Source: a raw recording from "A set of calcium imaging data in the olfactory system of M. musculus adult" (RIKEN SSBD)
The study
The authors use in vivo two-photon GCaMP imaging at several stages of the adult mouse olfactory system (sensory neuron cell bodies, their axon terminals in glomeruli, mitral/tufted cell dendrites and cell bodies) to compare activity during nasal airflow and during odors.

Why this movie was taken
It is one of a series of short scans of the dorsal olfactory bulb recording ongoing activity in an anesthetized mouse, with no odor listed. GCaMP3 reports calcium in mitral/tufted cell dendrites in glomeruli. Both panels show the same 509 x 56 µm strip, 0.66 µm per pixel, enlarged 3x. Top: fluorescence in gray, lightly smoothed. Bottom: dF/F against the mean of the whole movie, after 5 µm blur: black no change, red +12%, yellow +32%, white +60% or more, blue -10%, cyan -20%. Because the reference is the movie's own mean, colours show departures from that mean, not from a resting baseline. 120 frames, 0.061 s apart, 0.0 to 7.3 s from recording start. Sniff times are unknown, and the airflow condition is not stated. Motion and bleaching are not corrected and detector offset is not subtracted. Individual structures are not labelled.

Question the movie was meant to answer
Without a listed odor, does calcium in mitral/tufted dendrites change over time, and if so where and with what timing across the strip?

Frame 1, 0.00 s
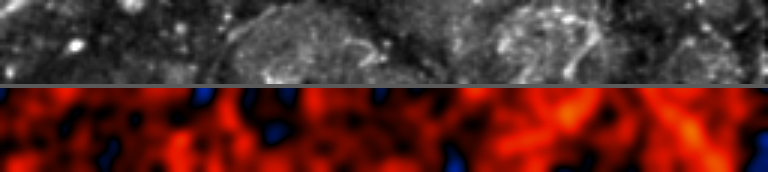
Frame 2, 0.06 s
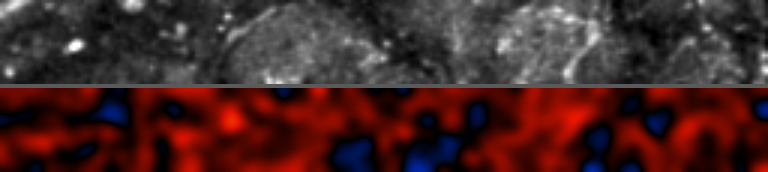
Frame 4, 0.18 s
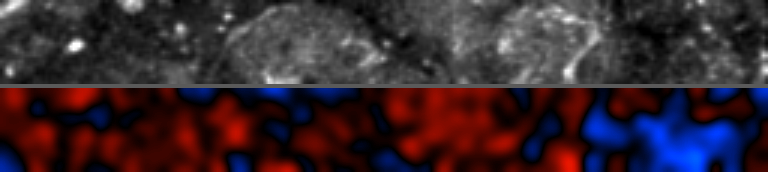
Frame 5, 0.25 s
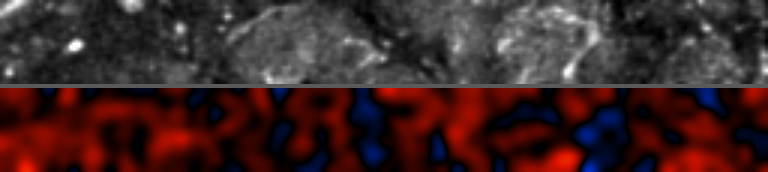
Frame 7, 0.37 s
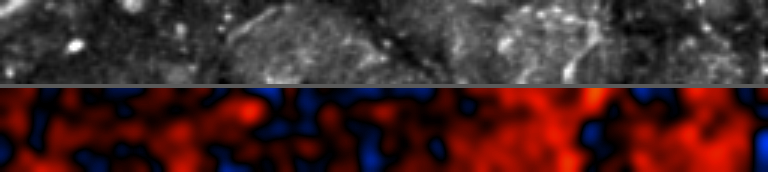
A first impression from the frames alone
Edge tissue cycles nearly opposite to the neighbouring third glomerulus, with the sign flipping across a narrow border. Seen: the edge is below its movie mean when the third glomerulus peaks (0.37, 1.04, 2.09, 3.13 s) and above it when the third dips (1.23, 1.84, 2.64, 3.31, 3.93 s). The kymograph taken at the edge shows the rhythm through the whole recording, and the earlier count was opposition in 19 of 20 cycles. Later edge peaks look weaker and its troughs deeper than early ones. Inference: this could be another glomerulus driven at another airflow phase, or one inhibited by the third. Two neighbouring territories half a cycle apart without odor would mean ongoing input carries glomerulus-specific phase, not just amplitude. A bright structure cut by the image border and moved by breathing is the main rival.

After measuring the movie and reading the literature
Neighbouring smell-circuit patches pulse nearly half a cycle apart
In one recording with no odor listed, a small border-cut patch of labelled dendrites was dim at all 21 brightness peaks of the round cluster beside it and peaked about 0.14 s later; measured sideways movement is too small to explain this, but a local focus change could not be excluded.

Mitral and tufted cells receive rhythmic input with every breath, even without odor. The first reader saw tissue at the strip's right edge cycling opposite to the glomerulus beside it, and feared a bright structure moving across the border.

What cannot be tested comes first. There is no calcium-insensitive channel, no breathing trace, no wider view and no drug. The opposite pair is one case in one movie and was not seen in the 2 other testable strips.

Within this movie the opposition is real. Both regions pulse at about 2.9 Hz. The edge is below its mean at 21 of 21 glomerulus peaks, and above its mean at 16 or 17 of 21 troughs, depending on detrending. The offset is 157 degrees, so the edge peaks about 0.14 s after the glomerulus in a 0.346 s cycle. None of 2000 surrogates locked as well, and none of 26 same-size tiles on the left came close. The sign changes within roughly 6-12 um across a dark gap. Late weakening is mostly a falling baseline.

Sideways motion is too small. A border-cut structure exists, but the breathing-rate shift of 0.03 pixel would change the edge by 0.2%, not the observed 7.5%. The oscillation follows brightness, not gradient. One number points the other way: fitted alone, the edge shows 0.052 pixel of vertical motion. A focus change confined to the edge stays possible; the patch does not look sharper when bright, which does not favour it. Blur and colour mapping can widen the border but do not create the phase, which appears in the gray panel too.

A weaker near-opposite patch lies inside the image, covering 3 adjacent of 50 tiles. It is scanned earlier in each frame, so its true offset is nearer 180 degrees.

The best reading is calcium in another set of mitral/tufted dendrites peaking at a later point of the same rhythm. That they form a separate glomerulus, that the rhythm is sniffing, and what sets the delay are untested. Amplitude coupling to the neighbour is too uncertain (r = 0.18, interval -0.27 to 0.63) to judge inhibition. A mitral-versus-tufted phase difference is documented.

Glomerulus-specific phase without odor is not new. The likely source, Iwata and colleagues (Neuron 2017), could not be opened; a later paper summarises it as glomerulus-specific oscillation from sniff-induced mechanosensation. This is a motion-tested example of known biology, so it scores low.

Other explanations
1. In-plane motion across the border: about 4%. Measured x motion is more than tenfold too small and the map follows brightness; the 0.052 px edge-only dy is the one contrary number.
2. Focus change or non-rigid motion confined to the right edge: about 13%. Axial change can scale with brightness. Against: distant spots steady, sharp sign change beside it, second near-opposite patch in the interior, and no sharpening when bright. Needs a red channel.
3. Detector undershoot, normalisation or blur: about 2%. Expected exactly 180 deg with coupled amplitude; found 157 deg and r = -0.03. Present in the gray panel too.
4. Hemodynamics: about 6%. No vessel seen over the patch; not tested directly.
Within the calcium account, mechanism untested:
5. Lateral inhibition by the neighbour: 15-20%. Neighbour peak height vs edge dip r = 0.18, 95% interval -0.27 to 0.63, n = 21: uninformative, not a disproof.
6. Mitral versus tufted difference in preferred phase: about 25% (known biology).
7. Glomerulus-specific timing of input or local circuitry: the remainder.

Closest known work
Nearest paper opened: PMC7378796 (passages). Same: sniff-locked calcium without odor, with tufted and mitral cells at different preferred phases (awake 95% CI 5.19-5.58 vs 0.42-2.07 rad). Differs: cell bodies and sensory terminals against a measured sniff; no adjacent dendritic territories in the passages read. Left as new: only this one micrometre-scale pair.
- Iwata et al. 2017 (not opened; through PMC12506969, passages opened, a check, and PMC13116878, passages opened). Same: glomerulus-specific no-odor oscillation in projection neurons. Unknown: whether a near half-cycle neighbouring pair is shown.
- PMC6597857 (passages opened). Same: clean-air inhalation can phasically suppress mitral and tufted cells. Differs: slow artificial inhalation, single cells.
- PMC3610170 (passages opened). Same: respiration-locked mitral/tufted calcium without odor. Differs: whole-bulb modulation, not opposite phases.
- PMC10957668 (passage opened). Review: mitral and tufted cells fire at different respiratory phases.

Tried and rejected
- Rigid motion: measured with positive control and simulated; too small.
- Gradient-shaped map expected from motion: not found.
- Refocusing: Laplacian test does not favour it but is not decisive.
- Exact inversion or undershoot: 157 deg, amplitudes not visibly coupled.
- Circular-shift null: uninformative for two rhythms; replaced by phase-randomised surrogates and same-size tiles.
- Using lack of amplitude coupling against inhibition: dropped, interval -0.27 to 0.63.
- Locating the strip in the full field: no better than flipped controls.
- Repeat in other strips: no clear opposite pair, 0 of 2.
- Source paper in PMC: not found.

